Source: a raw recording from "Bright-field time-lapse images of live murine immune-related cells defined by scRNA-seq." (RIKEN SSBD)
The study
The depositors filmed single live mouse cells, isolated each with an automated cell picker and profiled it by single-cell RNA sequencing, which gave its type. One set covers three cell lines (T cell, leukemia, hematopoietic progenitor); the other covers primary peripheral blood mononuclear cells (CD4+ T, CD8+ T and B cells).

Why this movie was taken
It is one of many single-cell recordings pairing live images with a sequencing-defined type, and was not chosen for any event. It follows one primary CD4+ T cell. Greyscale bright field, Nikon Ti2-E, 20x objective, one focal plane; brightness is optical contrast and depends on focus, not a reporter. 30 frames, 1 min apart, 0 to 29 min. The field is 32 x 32 µm, enlarged 4x (bicubic) to 0.08 µm per pixel, so fine detail is limited; contrast is fixed and no frames were dropped or averaged. The crop appears re-centred on the cell in each frame (inferred), so travel cannot be read from position and neighbours or debris may shift. Any other cell is of unknown type. No treatment, stimulus or control is recorded; medium, temperature and substrate are unknown.

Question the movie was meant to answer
What do the shape, outline and internal texture of this cell look like over 29 min, and do they change?

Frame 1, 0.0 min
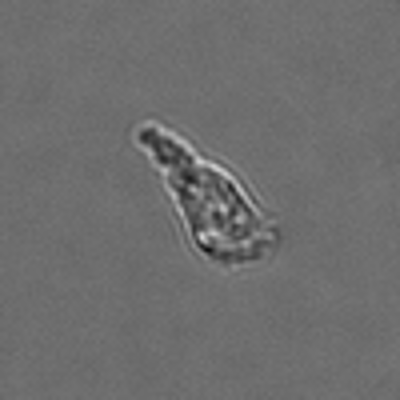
This CD4+ T cell is already polarised, in the "hand-mirror" form of a motile lymphocyte, rather than resting as a sphere. It is about 15 µm long and 6 µm across its body. One end is broad with a thin, irregular, low-contrast fringe, probably an actin-rich lamellipodium. The other narrows to a knobbed stalk about 2-3 µm wide, probably the uropod. Direction of travel cannot be confirmed from one re-centred frame, so this front-back assignment rests on shape.

In other work on crawling T cells, Rac-driven actin branching pushes the front forward while RhoA and myosin II squeeze the rear. The large nucleus fills most of the body, and the centrosome, mitochondria and other organelles gather behind it in the uropod. The dark granular material in the stalk and at its base fits that layout, and the mottled body is probably nucleus with a thin cytoplasmic shell, although single-plane bright field cannot separate them. The smooth, continuous margin along both flanks, with no blebs, suggests an intact, living cell.

No stimulus is recorded, so the cause of this polarity is unknown; contact with the substrate or serum factors are possible. The movie asks whether the cell keeps this axis, remodels it or rounds up over 29 min.

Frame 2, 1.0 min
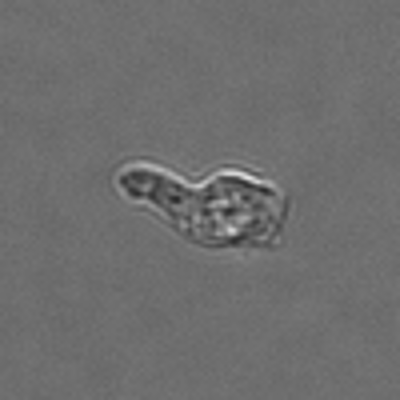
The T cell is crawling: in one minute its centre advances about 8 µm toward its broad end, measured against the faint fixed texture of the background. That settles the polarity, with the broad end leading and the stalk, a uropod, trailing. As it advances it turns and bends. The long axis swings about 30°, while the cell stays about 14-15 µm long with a body about 6 µm across. The broad end has turned further than the stalk, so the flank on the inside of the bend now has a deep notch where stalk meets body. That deformation and the forward step argue against a rigid cell simply rotating or drifting.

The turn is toward the side where the fringe protruded most at 0 min, as expected if the front steers and the rear follows. Probably actin assembly became biased to one side of the front, with cortical myosin tension helping shape the notch.

The stalk has rounded into a bulb about 3 µm wide, with less dense granularity, and the body's mottling is rearranged. Cytoplasm and organelles may have shifted, but rotation through one focal plane could also change this texture.

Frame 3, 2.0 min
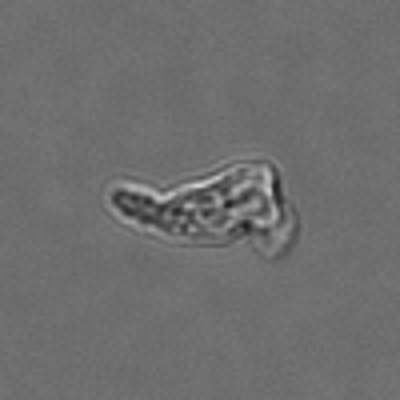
The T cell keeps crawling toward its broad end, about 11 µm in this minute, and pushes out a thin, fan-shaped sheet about 3 µm long from the front corner opposite the notch, where only a faint fringe lay a minute ago. The sheet is smooth, low in contrast and free of granules, as expected of a flat, actin-filled lamellipodium that excludes organelles. The rest of the front has flattened into a blunt, sharply contrasted edge about 4-5 µm wide, probably a thicker fold or ruffle, so thin protrusion is now concentrated at one corner.

The notch has moved closer to the stalk tip, from about 6 to 4 µm, and become shallower, and the body behind the front is now a tapering wedge. Both ends advanced about 10 µm over the background, so the notch was carried forward with the cell rather than fixed to the substrate, while contents probably flowed forward past it, helped by myosin contraction.

The long axis swung a further 15° or so toward the notch side. The new sheet lies on the outside of that bend, so it cannot have caused this turn; it may instead mark a new direction. The body's coarser ringed texture may reflect organelle rearrangement or a focus change.

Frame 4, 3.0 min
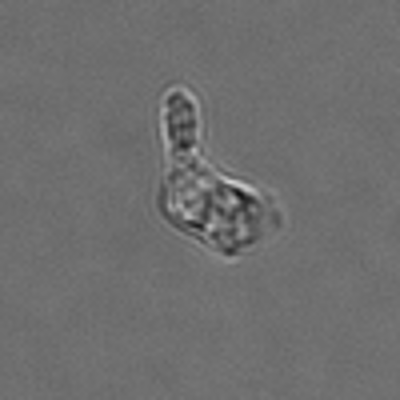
The T cell turns sharply and advances a full body length: its centre moves about 14 µm in one minute, toward the corner that carried the fan-shaped sheet. This supports protrusion at that corner having steered the cell, because the new track runs where the sheet pointed and not along the previous body axis.

The elbow is the shape of that turn. The stalk points about 65° away from its earlier direction and the body about 40°, leaving them at roughly 50° to each other. Its tip now stands about where the sheet-bearing corner was a minute ago, so the uropod is probably being drawn round the same corner that the front took. The whole cell has left its former position, so nothing suggests an anchored front with the rear pivoting around it. The notch deepened on the inside of the bend, where the cortex is folded most.

The sheet itself is gone: the leading corner is granular and blunt, and only a faint fringe, about 1.5 µm deep, lies farther along the front. The lamellipodium was probably filled by advancing cytoplasm, with new actin assembly starting alongside. The stalk has become a straighter cylinder, about 5 µm long and 2.5 µm wide, and keeps its dense granules, consistent with organelles held in the uropod.

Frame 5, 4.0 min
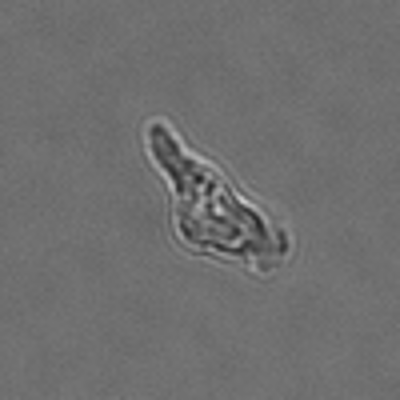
The T cell crawls about another 12 µm and straightens its elbow as the uropod follows the front out of the turn. The body keeps roughly its direction while the stalk swings about 20-25° into line, halving the bend and nearly erasing the deep notch; the cell measures about 15 µm end to end. The rear now lies where the front's blunt, granular corner was a minute ago, so the cell has again moved nearly its whole length. The rear is trailing along the path, with forward traction and cortical tension probably drawing it into line, although adhesion remains unseen.

The track ran through that blunt corner and not toward the faint fringe beside it, so not every thin protrusion steers the cell.

At the front there is now a lobed, granule-free sheet about 2-3 µm deep, with a dense curved rim that is probably a ruffle. Because the cell has advanced so far, this must be largely new actin assembly on fresh ground. The body tapers toward this sheet and bulges farther back, so the protrusion has outrun the bulky contents, probably including the nucleus.

The stalk is thinner and smoother, while dense granules lie at its base. Organelles may have moved forward out of it, but a focus change could also hide them.

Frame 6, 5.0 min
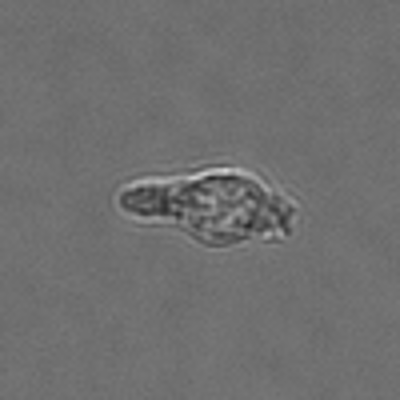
The T cell draws itself into a nearly straight line, with front, body and uropod aligned, while crawling about 9-10 µm. The stalk swung about 60° and the body about 30° the same way, removing most of the remaining bend. The whole cell moved forward, so the larger swing of the rear is again what a trailing uropod does as it is pulled onto the front's new course. That course veers toward the side that carried the dense curved ruffle, consistent with actin assembly there having steered the turn, though one turn cannot prove it.

The body has filled out into an oval about 6 µm wide, bulging on both flanks, and a shallow neck sets it off from the front. Its bulk, probably mostly nucleus, now sits midway instead of along one flank. The smooth sheet has become a crumpled, granular tuft about 3 µm long, probably folding into ruffles, although cytoplasm or organelles could have entered it.

The stalk has thickened to about 2.5 µm, with a dense band across its base. Organelles may be gathered there, or the cortex may be folded; one focal plane cannot tell.

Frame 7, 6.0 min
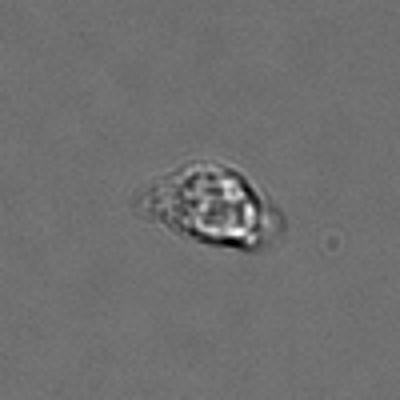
The T cell is pulling its rear into its body at the end of a run. Its centre still advanced about 7 µm, but the two ends moved unequally: the rear edge came forward about 8-9 µm and the front about 6 µm. The cell therefore shortened from about 14 to 10-12 µm, and its body became a compact wedge about 6-7 µm wide. The distinct uropod stalk is no longer visible. Myosin-driven retraction of the rear explains this well, although the last of the stalk could have tilted out of focus.

The outer halo has become a dark rim with bright patches inside, so either the cell thickened or lifted, or focus shifted; the new internal texture therefore cannot be read as organelle movement.

The rear now tapers into a thin, faint, granular fringe, probably what remains of the uropod. At the front, the crumpled tuft has given way to a sharp, blunt edge with a smooth, clear, dome-like outline about 2 µm across beside it, possibly a bleb or out-of-focus membrane. Because movement continued in the same direction, the earlier front and rear labels still hold up to this point, but the loss of both specialised ends suggests the axis is collapsing.

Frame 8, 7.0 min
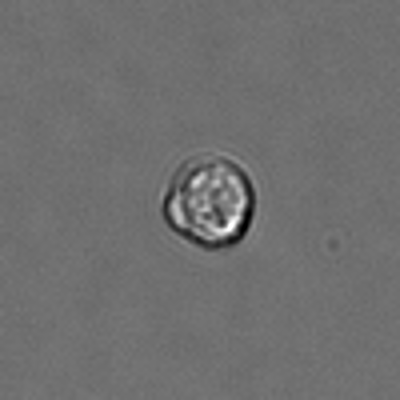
The T cell stops crawling as it rounds up. After covering roughly 7-14 µm in each of the previous six minutes, its centre now moves less than about 0.5 µm. It is a near-sphere about 7 µm across, down from 10-12 µm long, and both the granular fringe and the clear dome at the opposite end are gone. Both ends were drawn in, so the front-back axis collapsed in place. Probably actin-driven protrusion stopped while cortical myosin tension pulled the membrane inward. A cell that tipped upright and is seen end-on could look similar. The continuous, thick rim fits a taller, rounder cell, although focus also affects it.

One smooth, granule-free bulge, about 3 µm wide and 1-1.5 µm deep, remains on the side where the fringe was. It may be a bleb, a remnant of the retracted uropod or a new protrusion. A curved boundary separates it from a rounded, mottled compartment about 5-6 µm wide, probably the nucleus, now surrounded by an uneven cytoplasmic shell. The sharp, unbroken margin gives no sign of lysis.

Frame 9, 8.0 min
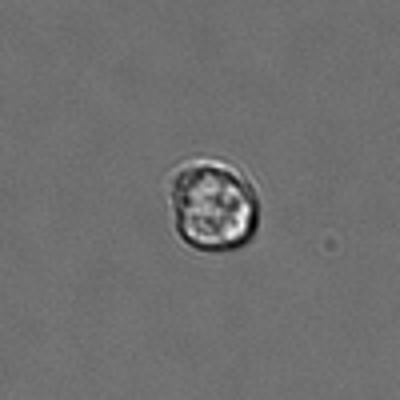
The T cell stays rounded, about 7 µm across, so the collapse of its front-back axis has lasted at least another minute and it has not rebuilt a uropod or broad front. The smooth bulge has gone, leaving a slightly flattened, faintly indented flank. Disappearance within a minute suits a bleb whose membrane was pulled back as actin and myosin reassembled beneath it, or the last of the uropod being absorbed. A loosely attached round cell could also have rolled the bulge out of view.

The margin is still uneven. Next to the lost bulge, a granular shoulder about 2 µm wide has a weaker edge, while the opposite side keeps a thick, smooth rim. The shoulder may be ruffled cortex or an early protrusion, but the bright crescent beside it could reflect tilt or focus. The curved boundary I took as the probable nuclear edge is no longer traceable, so that assignment is weaker; rolling, internal rearrangement or focus could each explain the changed mottling.

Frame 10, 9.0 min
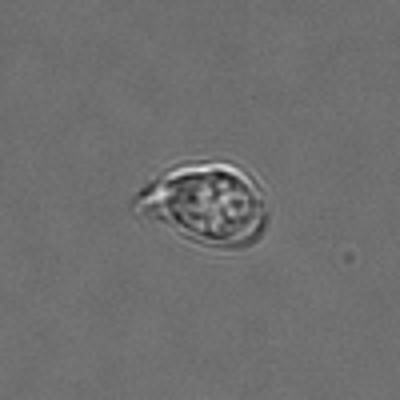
The T cell has broken its rounded symmetry and become a teardrop, lengthening from about 7 to 10.5 µm while its body narrows to about 6 µm. The rounding was therefore brief and reversible rather than a sign of dying. Probably actin and myosin became unevenly distributed around the cortex again. Such a quick change also keeps alive the alternative that the cell had tipped upright and has now partly lain down. Loss of the thick, dark rim fits a lower, flatter cell, though focus may contribute.

A tapered point about 2.5 µm long now extends from the side that held the granular shoulder, which is the side of the former uropod. Its tip lies about 4 µm beyond the rounded cell's edge, while the opposite end drew in by about 1 µm and the centre shifted about 2 µm toward the point. The point was therefore pushed out, and is not a tail left behind by a cell moving the other way. It may be a brief protrusion toward the old rear, or a remnant of the old uropod attachment pulling the cell back.

The broad end carries a smooth, granule-free crescent about 1 µm deep along one corner, possibly a second protrusion, but the cell did not move that way. The finely mottled contents stop at the base of the point, so the bulky nucleus probably remains in the body.

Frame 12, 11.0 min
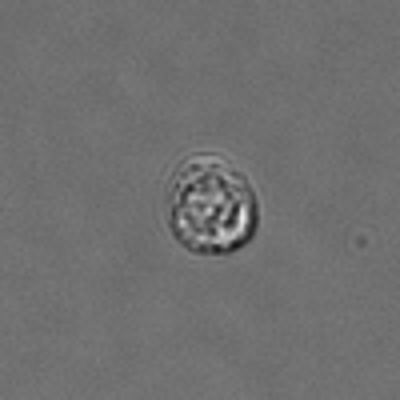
The T cell has lost its teardrop axis and rounded up a second time, so it is switching between elongated and rounded states over a few minutes. The tapered point went first: within a minute the cell shortened from about 10.5 to 8.5 µm and widened to about 7 µm. It did so mainly by moving its body about 1.5-2 µm into the ground the point had covered, while the opposite edge retreated by a similar amount. That is what a brief advance toward the point would look like, or a cell hauled in on a short tether; it is not a uropod being drawn up into a stationary body. Tipping upright could again give this outline, and the returning dark rim fits a taller cell or a focus shift.

The faint, smooth crescent at the former broad end outlasted the point by a minute but did not lead the cell anywhere. In the second minute it faded, and a clear cap about 1 µm deep and 3-4 µm wide appeared roughly a quarter-turn around the margin. Dark granules line its base, as expected if an actin-rich protrusion or a bleb excludes organelles. The cell may be starting a front in a new direction, although rolling could have carried the old crescent there.

It stepped only about 1.5 µm in each of these minutes, so no sustained crawling has resumed. The intact margin still gives no sign of lysis.

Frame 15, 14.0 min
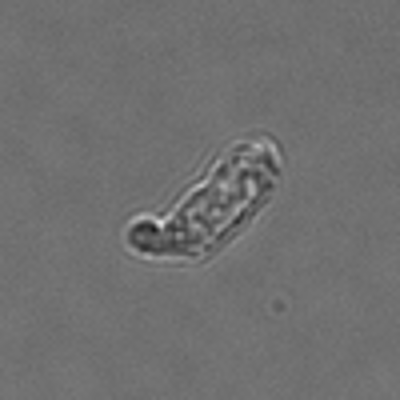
The T cell has repolarised abruptly and started crawling again after staying round and nearly still for two more minutes. At 12 and 13 min its body was still about 7 µm across and moved less than 1 µm per minute. Then, within one minute, it stretched to about 14 µm long and narrowed to about 4.5 µm, and its centre moved about 7 µm. The rear stayed within the rounded cell's footprint while the front pushed about 7-9 µm beyond it. A sphere and a cylinder of those sizes hold similar volumes, so reshaping alone could explain this. A 4.5 µm-wide cell standing on end should not look 7 µm wide, which weakens simple tipping for this episode, though partial tilt remains possible.

The clear cap persisted on roughly the same side as a faint fringe, then a bright crescent, and the cell advanced that way, with a thin rim about 1 µm deep on its leading broad end. That supports the cap as an early front rather than a transient bleb. At the other end, a dense, bent knob about 2.5-3 µm wide, notched on one flank, is probably a rebuilt uropod.

Probably actin growth at the cap and myosin squeezing of the flanks and rear drove the elongation, pressing the nucleus into a longer shape.

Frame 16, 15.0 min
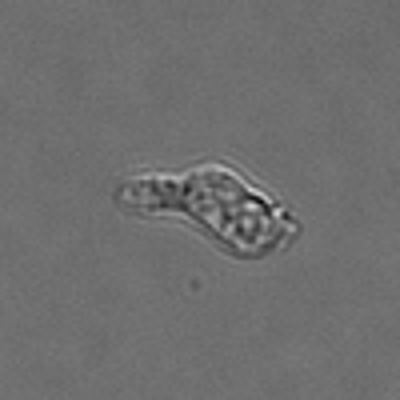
The T cell stays polarised, crawls about 7 µm and redirects its front. The body has swung about 75-80° while the uropod's axis turned only about 10-15°, so the bend between them has flipped to the other flank. The front leads the turn and the rear has yet to follow: the uropod now lies where the middle of the cell was a minute ago and still points along the older course. This is steering by the front, with the rear trailing.

The dense knob has drawn out into a straight stalk about 5 µm long and 2.5-3 µm wide. Its notch has opened out and dark granules gather at its base, as expected of a uropod trailing under tension. A small ruffled corner, about 1-1.5 µm long, now protrudes at the broad end, probably where actin is assembling.

A nearby speck keeps its place relative to the background texture, so it is fixed and the movement is the cell's own. About 7 µm in a minute toward the broad end is ordinary T-cell crawling; in lymph nodes the average exceeds 10 µm per minute [PMC4865483].

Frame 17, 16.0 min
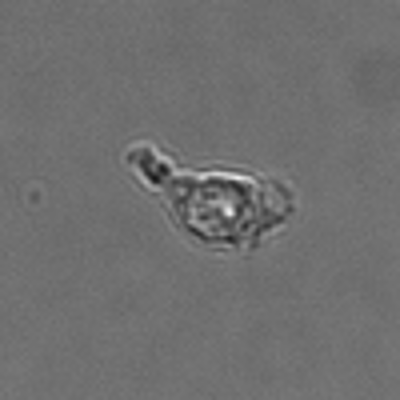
The T cell makes its fastest step of this run, about 14 µm in one minute, nearly a full body length, and spreads a broad lamellipodium. It moved toward its broad end, roughly along the body axis of a minute ago. A fixed speck and the background texture agree on this distance, so it is the cell's own travel.

The small ruffled corner has given way to a pale, mostly granule-free sheet about 3 µm long across the broad end, with a stub about 1 µm long at its flank. Actin assembly has probably widened along the front. The bulky, mottled contents, probably including the nucleus, stop at the sheet's base, as expected if the actin network excludes organelles.

The uropod is set off more sharply. It has shortened from about 5 to 4 µm and become denser beyond a tight neck, probably through myosin contraction and organelle packing, though focus may add contrast. It swung about 40-45°, onto the line the front had taken, while the body turned about 20-25° the opposite way, flipping the bend again. The uropod now lies close to where the front was a minute ago, so its swing is that of a rear drawn along the cell's curved path.

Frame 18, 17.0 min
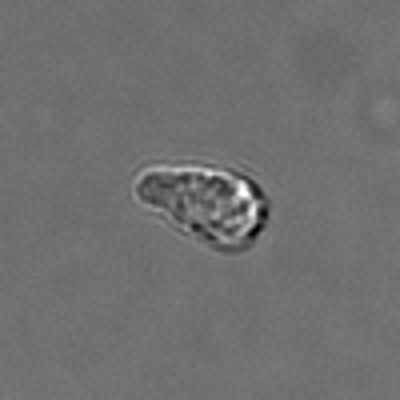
The T cell contracts along its axis and slows without losing its polarity. Its centre still advanced about 4.5 µm toward the broad end, but the rear edge came forward about 5 µm and the front only about 2 µm. The cell therefore shortens from about 14 to 11 µm and turns from a body with a necked stalk into a smooth club. The tight neck has opened, and the uropod now merges into the body as a rounded lobe about 3 µm wide, lying more nearly in line with it. Probably the constriction relaxed while myosin tension drew the rear inward, letting cytoplasm flow through. The stalk's dense granules have faded, so organelles may have moved forward or lost focus.

At the front, the pale sheet and its flanking stub are gone. A smooth, sharply contrasted crescent about 1 µm deep caps the broad end. The lamellipodium probably folded back into a thicker rim, though a broad bleb, a lifted front or a focus change could look similar. Loss of the sheet fits the slower front.

Shortening with a contrasty rim, while the rear gains on the front, also preceded the first rounding, but here both ends remain distinct.

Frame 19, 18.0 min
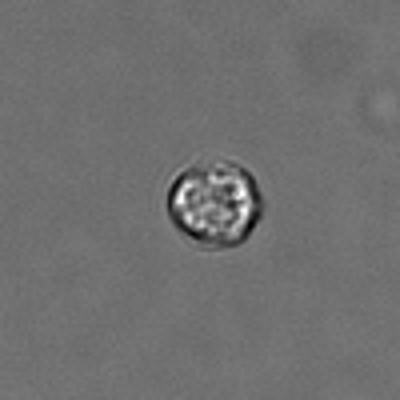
The T cell has rounded up a third time, losing the axis it rebuilt at 14 min. It shortened from about 11 to 7.5 µm, the lobed uropod has merged into the body, and the smooth crescent at the broad end is gone. As before the first rounding, shortening with a contrasty rim came a minute ahead, so that shape now looks like an early stage of collapse. Probably protrusion failed at the front and myosin tension drew the rear in, although partial tipping remains possible.

The thick rim and bright inner patches fit a taller cell or a focus shift, so the coarser texture is not firm evidence of organelle movement. One stretch of margin about 2-3 µm long is weaker and granular, perhaps ruffled cortex or a site of new protrusion.

Two blurred background marks barely shifted relative to the cell. If they are fixed, its centre moved less than about 1 µm, suggesting that travel has paused.

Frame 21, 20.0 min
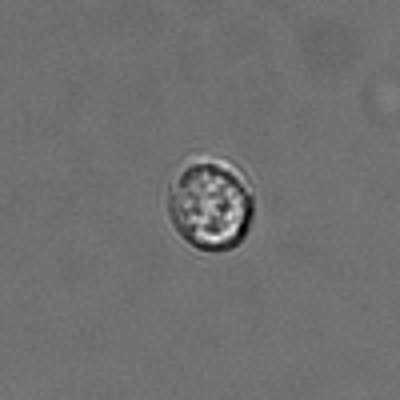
The T cell stays rounded for two more minutes, but its margin has become asymmetric again, so it may be starting a new front without yet building a uropod. It changes only from about 7.5 × 7 µm to a slight oval, about 8 × 6.5-7 µm. At 19 min a pale rim bordered the contents, and a small granular corner stood out on one flank. A minute later that corner is gone, and a smooth, granule-free crescent about 1 µm deep covers part of the margin, including the stretch that was weak and granular at 18 min.

A dark boundary separates the crescent from the mottled contents, as expected of an actin-rich protrusion that excludes organelles. A similar cap preceded the repolarisation at 14 min, but a broad bleb, tilt or focus change could look the same.

The blurred background marks shift by only about 1 µm or less relative to the cell. If they are fixed, travel remains paused and the crescent is not yet producing forward movement.

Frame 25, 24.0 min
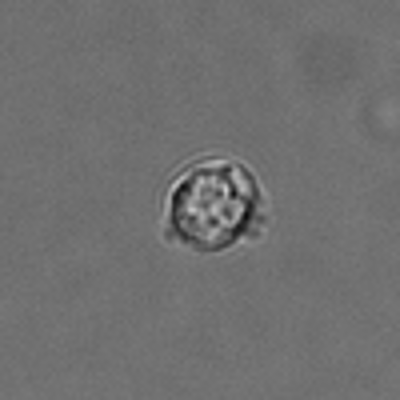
The T cell spends these four minutes making short-lived protrusions without committing to a front-back axis, so the crescent at 20 min did not lead to repolarisation as the cap before 14 min did. Granular contents filled much of the crescent region by 21 min, while a small knob showed on the far side. By 22 min the cell tapered toward the crescent region into a ruffled tip. A minute later the cell was a smooth oval, about 7.5 × 6.5 µm, and had shifted about 2 µm toward the tip: its far edge drew in while the tip's edge stayed nearly in place. The tip was therefore taken up by the body in one small forward step that was not continued.

Now, back at about 7-7.5 µm, it has a clear crescent and an adjoining granule-free pocket, about 1 µm deep, plus faint granular fringes on two separate flanks. Several actin-rich sites probably compete without one suppressing the rest, and no uropod has formed. Blebs could also make clear pockets, and focus or rolling could expose different edges.

Apart from that step the cell moved less than 1 µm per minute, and its net shift over the four minutes is only about 1-1.5 µm. Its repeated reshaping favours an active, living cortex.

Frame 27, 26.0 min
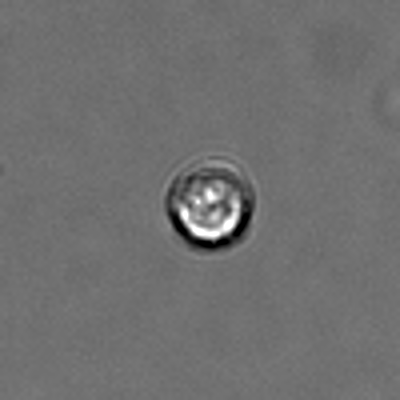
The T cell abandons its competing protrusions and tightens into a smooth near-sphere about 7 µm across, its most regular outline for several minutes. The granular fringes largely went first: by 25 min only a slight corner remained where one had been, and the granule-free pocket had gone. By 26 min that corner is lost too. Probably actin assembly failed at these sites and cortical tension drew the membrane in, perhaps with looser attachment to the substrate.

One pale crescent, up to about 1 µm deep, persists throughout on the same side. It could be a surviving actin-rich front, but no uropod has formed opposite it. A very strong rim spreads around that opposite side, which fits a taller or lifted cell, although a focus change could produce it, so the brighter interior is not evidence of organelle movement.

If the background marks are fixed, the cell's centre shifted only about 1-1.5 µm, and away from the crescent, so the crescent is not yet leading travel. The smooth, unbroken margin gives no sign of blebbing death or lysis.

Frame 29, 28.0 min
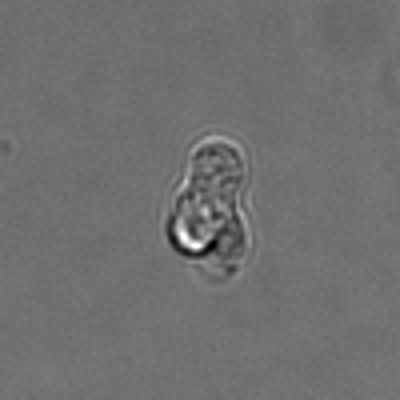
The T cell has repolarised for the first time since the rounding at 18 min, in an untidy form. At 27 min it was still about 7 µm across, but the heavy rim had thinned and the margin roughened, as if the cortex were loosening or the cell settling. Within the next minute it stretched to about 12 µm. A granule-filled lobe 4-4.5 µm wide, capped by a smooth pale rim, lies on the former crescent side. The other end is split by a notch into a thick, high-contrast lobe and a flatter one, with a thin, faint sheet about 2 µm deep beyond them.

If the background marks are fixed, the crescent end barely moved while the opposite end advanced about 4-5 µm. The thin sheet is therefore probably the actin-rich front, and my suggestion at 26 min that the crescent might be the front is weakened. Myosin squeezing probably pushed contents forward unevenly, making the notch. No compact uropod stalk has formed, and drifting marks or a cell lying down from a tilt could alter this reading.

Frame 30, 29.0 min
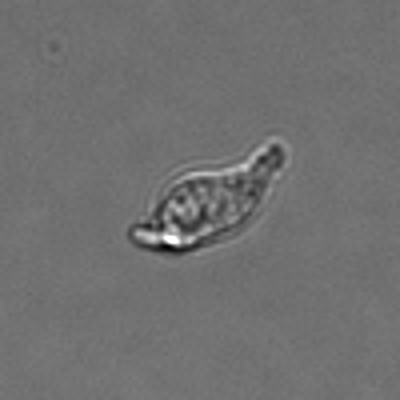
The T cell completes its repolarisation, crawls off in a new direction and ends the movie much as it began, as a hand-mirror shape. It stretched from about 12 to 14 µm and its body narrowed to about 5 µm, while the axis swung roughly 60°. Its centre moved about 8.5 µm toward the side of the 28 min sheet, against both a fixed speck and the background texture, which confirms that side as the front. The broad former crescent end was drawn forward by a similar distance and has probably tapered into a stalk about 3 µm long and 2 µm wide with dense granules. It is most likely a new uropod, squeezed out by myosin as the nucleus and cytoplasm moved forward.

At the leading end, the notch and thin sheet have been replaced by a narrow, high-contrast process about 3 µm long, probably a folded or lifted lamellipodium. The cell now heads roughly at right angles to its run before 18 min.

Over 29 min, then, this cell alternated between crawling as a polarised cell and sitting nearly still as a rounded one. The rounding was reversible and probably not a sign of dying; the trigger for each switch remains unknown.

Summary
This CD4+ T cell alternates between crawling in a front-back polarised form and sitting nearly still in a rounded form. In other T cells, Rac-driven actin assembly extends the front while RhoA and myosin II contract the rear uropod. The same machinery probably acts here, but no molecule was imaged.

Although the crop follows the cell, faint fixed background texture and a stationary speck reveal its travel: about 120 µm of path and 85 µm net in 29 min. From 0 to 6 min it crawled 7-14 µm per minute, always broad end first, as a bending hand mirror 13-15 µm long whose uropod followed the path of the front. It shortened by 6 min, and at 7 min was a stationary sphere about 7 µm across. A teardrop at 9 min moved it only about 2 µm, toward the point. At 14 min it stretched to about 14 µm within one minute and ran again, by up to 14 µm per minute, until it slowed at 17 min. From 18 to 27 min it stayed largely rounded and moved mostly less than 1 µm per minute, with short-lived crescents, fringes and a ruffled taper at 22 min. It repolarised at 28 min and crawled off at 29 min as a hand mirror again. Repeated recovery and an intact margin indicate a living cell; what triggered each switch is unknown.

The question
Shape and outline change clearly and repeatedly. Polarised frames (0-5, 14-17 and 29 min) mostly show a broad body, an irregular or ruffled front and a narrower uropod; 6 and 28 min are transitional, and the 9 min teardrop is a brief protrusion. Rounded frames (7-8, 10-13 and most of 18-27 min) show a compact cell, often with a contrasty rim and, at times, a clear crescent.

The movie answers the question clearly for shape and outline, but only partly for texture. The mottling and granules rearrange, and dense granules often lie in or near the uropod (0, 15 and 29 min). However, rotation, cell height and focus also change texture, so nucleus and organelles cannot be identified securely.

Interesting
1. Rounding is a stop. Every long step (4-14 µm per minute) ended in a polarised or newly shortened frame, whereas the rounded cell moved 0-2 µm per minute. Before both main stops, at 6 and 17 min, the rear advanced faster than the front, so the cell shortened as it slowed. Confidence is high for the coupling, with the stationary speck agreeing with the texture to within 1 µm; before 6 min only the texture is available. Bistable polarity is a guess. Fast imaging with actin and myosin reporters, plus Rac or ROCK inhibition, would test it.

2. Pauses may help the cell change direction. It left the first pause about 45° from its earlier course and the second about 90° from it. In CEM T cells, cAMP bursts retract the lamellipodium and cells repolarise at a mean of about 108° [PMC8173256], and in human T cells spontaneous pauses coincide with calcium signals [PMC5747518]. Either could act here, but two events are few and the cell also turned sharply at 2-3 and 14-15 min without stopping. cAMP and calcium reporters would test it.

3. A clear crescent does not reliably predict the front. The sheet at 2 min and the cap at 11-13 min lay where the cell then went, but the crescents at 9 and 20 min did not lead to runs, and the crescent side at 26 min became the rear by 28-29 min. Competing actin sites or blebs could explain this. Confidence is moderate, because rolling could move a crescent. Actin and membrane labels would separate the two.

